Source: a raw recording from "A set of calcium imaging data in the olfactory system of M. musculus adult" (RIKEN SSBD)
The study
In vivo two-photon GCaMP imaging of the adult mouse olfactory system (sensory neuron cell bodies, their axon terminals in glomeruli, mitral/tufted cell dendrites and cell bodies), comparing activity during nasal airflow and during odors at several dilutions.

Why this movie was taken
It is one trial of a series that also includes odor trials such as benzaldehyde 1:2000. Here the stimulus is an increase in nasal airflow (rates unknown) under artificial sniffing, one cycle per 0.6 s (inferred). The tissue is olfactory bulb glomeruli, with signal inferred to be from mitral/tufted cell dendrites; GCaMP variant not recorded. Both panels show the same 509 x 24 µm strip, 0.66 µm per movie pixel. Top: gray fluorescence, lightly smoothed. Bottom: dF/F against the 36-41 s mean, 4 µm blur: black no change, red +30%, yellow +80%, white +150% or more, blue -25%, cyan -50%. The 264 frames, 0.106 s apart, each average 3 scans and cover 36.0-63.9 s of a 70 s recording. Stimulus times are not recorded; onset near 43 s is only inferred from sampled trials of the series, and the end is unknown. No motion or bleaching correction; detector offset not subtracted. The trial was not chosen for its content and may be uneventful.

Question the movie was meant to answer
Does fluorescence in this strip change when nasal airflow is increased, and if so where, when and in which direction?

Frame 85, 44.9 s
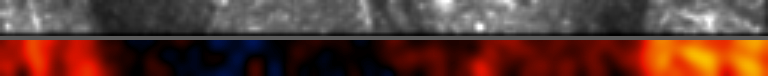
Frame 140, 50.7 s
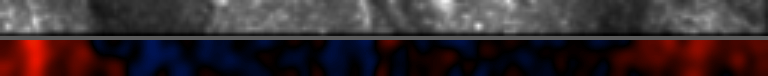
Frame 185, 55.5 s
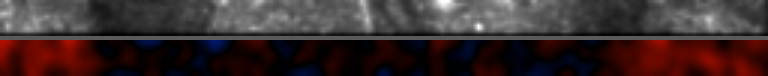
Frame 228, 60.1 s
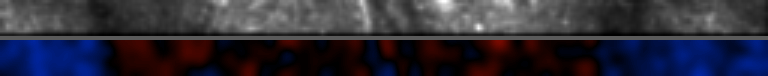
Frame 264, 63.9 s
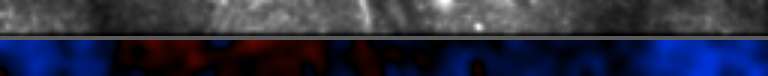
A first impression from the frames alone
A dim glomerulus runs opposite to its strongly driven neighbour: mostly low during the response, raised and pulsing afterwards. Seen: in most sampled frames from 45.5 to 55.1 s this patch lies slightly below reference (clearest at 47.9 and 52.7 s) while the adjacent end glomerulus is raised. From 57.4 s the signs swap, and the patch grows to about +12% at 61.5 s and pulses again at 63.1 s while its neighbour is held low. The late rise fills the patch up to sharp borders. Inference: lateral inhibition through short-axon or periglomerular cells, followed by disinhibition or rebound, would give this reciprocity. The rise builds over about 4 s although the neighbour's loss is already established, so simple release at one speed does not fully explain it. Earlier notes treated the individual dips as sniff troughs; the sign change across the whole period is the new point.

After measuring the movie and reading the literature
Odor-tuned glomerulus brightens after airflow increase ends
In one mouse trial, a dim spot in the smell center that answers strongly to benzaldehyde brightened in sniff-timed pulses a few seconds after its airflow-driven neighbor had gone quiet; a slight dip while the neighbor was active is less certain.

Two tests limit this finding and come first. The slight dip of the dim patch during the airflow response does not clearly exceed slow wander (surrogate p = 0.02-0.22). And nothing available tests the cause: there is no repeat air trial, flow trace or drug.

What stands is the late rise. After 59 s, 9 of 9 sniff cycles in the patch are above reference and 8 of 9 in its core exceed every cycle before the stimulus. The core averages +12%. The pulses follow the artificial sniff and keep the phase of the end glomeruli. Meanwhile the left end glomerulus is low in 9 of 9 cycles, about -16%. The patch is a true glomerulus: benzaldehyde drives it by about 100% in the sister movie, and the late rise fills the same outline (r = 0.74). Lateral movement predicts at most 0.4%.

'Opposite to its neighbor' is too strong. The patch first rises, beginning a cycle before the neighbor responds. During the stimulus the two covary positively (r = +0.58), although the patch's cycle means are below reference in 15 of 15 (-2.7%). The late rise follows the neighbor's fall by 2.2-2.6 s, long for plain release from inhibition.

The sister movie shows a clearer version of the pattern elsewhere. With the dim glomerulus driven by odor, 2 of 2 middle glomeruli are low in 15 of 15 cycles and high in 9 of 9 afterwards, with shorter delays. This is not a rule for the strip: in the air trial the glomerulus before the bright process is low in only 6 of 15 and the next in 0 of 15. That movie also drifts more (0.29 px, texture r 0.89-0.95), though shift predicts at most 0.2% in those glomeruli.

Mild suppression with later rebound is my leading reading, at about 40%. Spontaneous change in this glomerulus and a return of faint benzaldehyde or other input remain serious rivals; the baseline is short and the quiet patch once reached +8.9%. In published work, suppression of some mitral/tufted glomeruli scales with excitation of others, and suppression usually comes with reduced glutamate, with little evidence for lateral inhibition.

The likely source, Iwata and colleagues 2017 (inferred), could not be read. What may be new is only the delayed, sniff-locked rise after airflow, in one glomerulus and one trial. Repeated air trials before any odor would decide it.

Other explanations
1. Slow spontaneous change of excitability in this glomerulus (about 30%). For: dip within p = 0.02-0.22 of wander; onset bump precedes the neighbor's response; the patch reached +8.9% before stimulus in the odor trial; delayed bursts. Against: late rise p at most 0.0032 under surrogates, but these rest on only about 7 s of baseline per trial.
2. Changed sensory or glutamate input, including faint benzaldehyde returning in the line or nose (about 25%). For: the bursts are sniff-locked, in phase with driven glomeruli, and fill exactly the benzaldehyde glomerulus; suppressed mitral/tufted calcium usually goes with less glutamate. Against: nothing decisive; trial order and flow unrecorded.
3. Motion, focus, bleaching or scatter (about 5%). A 0.15 px lateral shift predicts at most 0.4% in the patch, not 12%; texture r stays 0.98 in the air trial; scatter from the neighbor has the wrong sign in both periods. Focus drift is not fully excluded. The odor trial is less clean: shift up to 0.29 px and texture r 0.89-0.95, but shift predicts at most 0.2% in the middle glomeruli and does not remove a sniff rhythm. 
4. Inhibition from this one neighbor (part of the best reading, at most 15%). Against: positive covariation during the stimulus, delay, and the far end glomerulus driven at the same time.

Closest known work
Nearest opened: PMC11908152: in mitral/tufted glomeruli of awake mice, suppression in some scales with excitation in others, benzaldehyde included; 14% purely suppressed. Same: driven and suppressed glomeruli in one field. Different: odor, not airflow. Left as new: only a delayed, sniff-locked rise of one odor-tuned glomerulus after an airflow increase, in one trial; no post-stimulus rebound is described in the passages I read.
PMC8059884 (opened passages): mitral/tufted suppression nearly always accompanied by reduced glutamate, little evidence for lateral inhibition; bears against the reader's mechanism; odor only.
PMC3027679 (opened passages): nasal flow changes in rats, deodorized air included, with suppressive respiration-locked units; electrophysiology, not glomerular imaging.
PMC13116878 (opened passages): basal glomerular activity depends on airflow; no late rise in the passages read.
PMC3578271 (abstract only): juxtaglomerular neurons coding odor offset.
PMC4254087 (abstract only): slow spontaneous mitral bursting, in favor of rival 1.

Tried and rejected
Lateral shift as cause: rejected, predicts at most 0.4%. Neighbor scatter: rejected, wrong sign. Dip as mere sampling of sniff troughs: rejected, whole-cycle means are low in 15 of 15; dip beyond slow wander: not established. Mirror image of the neighbor during the stimulus: rejected, r = +0.58. My earlier rule that non-driven glomeruli go low then high: narrowed, 3 of 5 glomerulus-trials. My earlier statement that the late peak is four times the largest baseline swing: withdrawn; 1.8 times when the odor trial's quiet period is counted. 
Odor trial as a control for the dim patch: not valid, it is driven there and ends low (1 of 9 late cycles above zero).
Could the processing have made it? Averaging three scans and lightly smoothing cannot make a delayed rise with a glomerular outline. The 36-41 s reference can shift every percentage by a few points, enough to matter for the dip but not for the rise. The excerpt ends at 63.9 s while the rise is falling and leaves about 7 s of baseline. I measured from 8-bit, gamma-decoded images; unknown black level and detector offset make amplitudes uncertain.

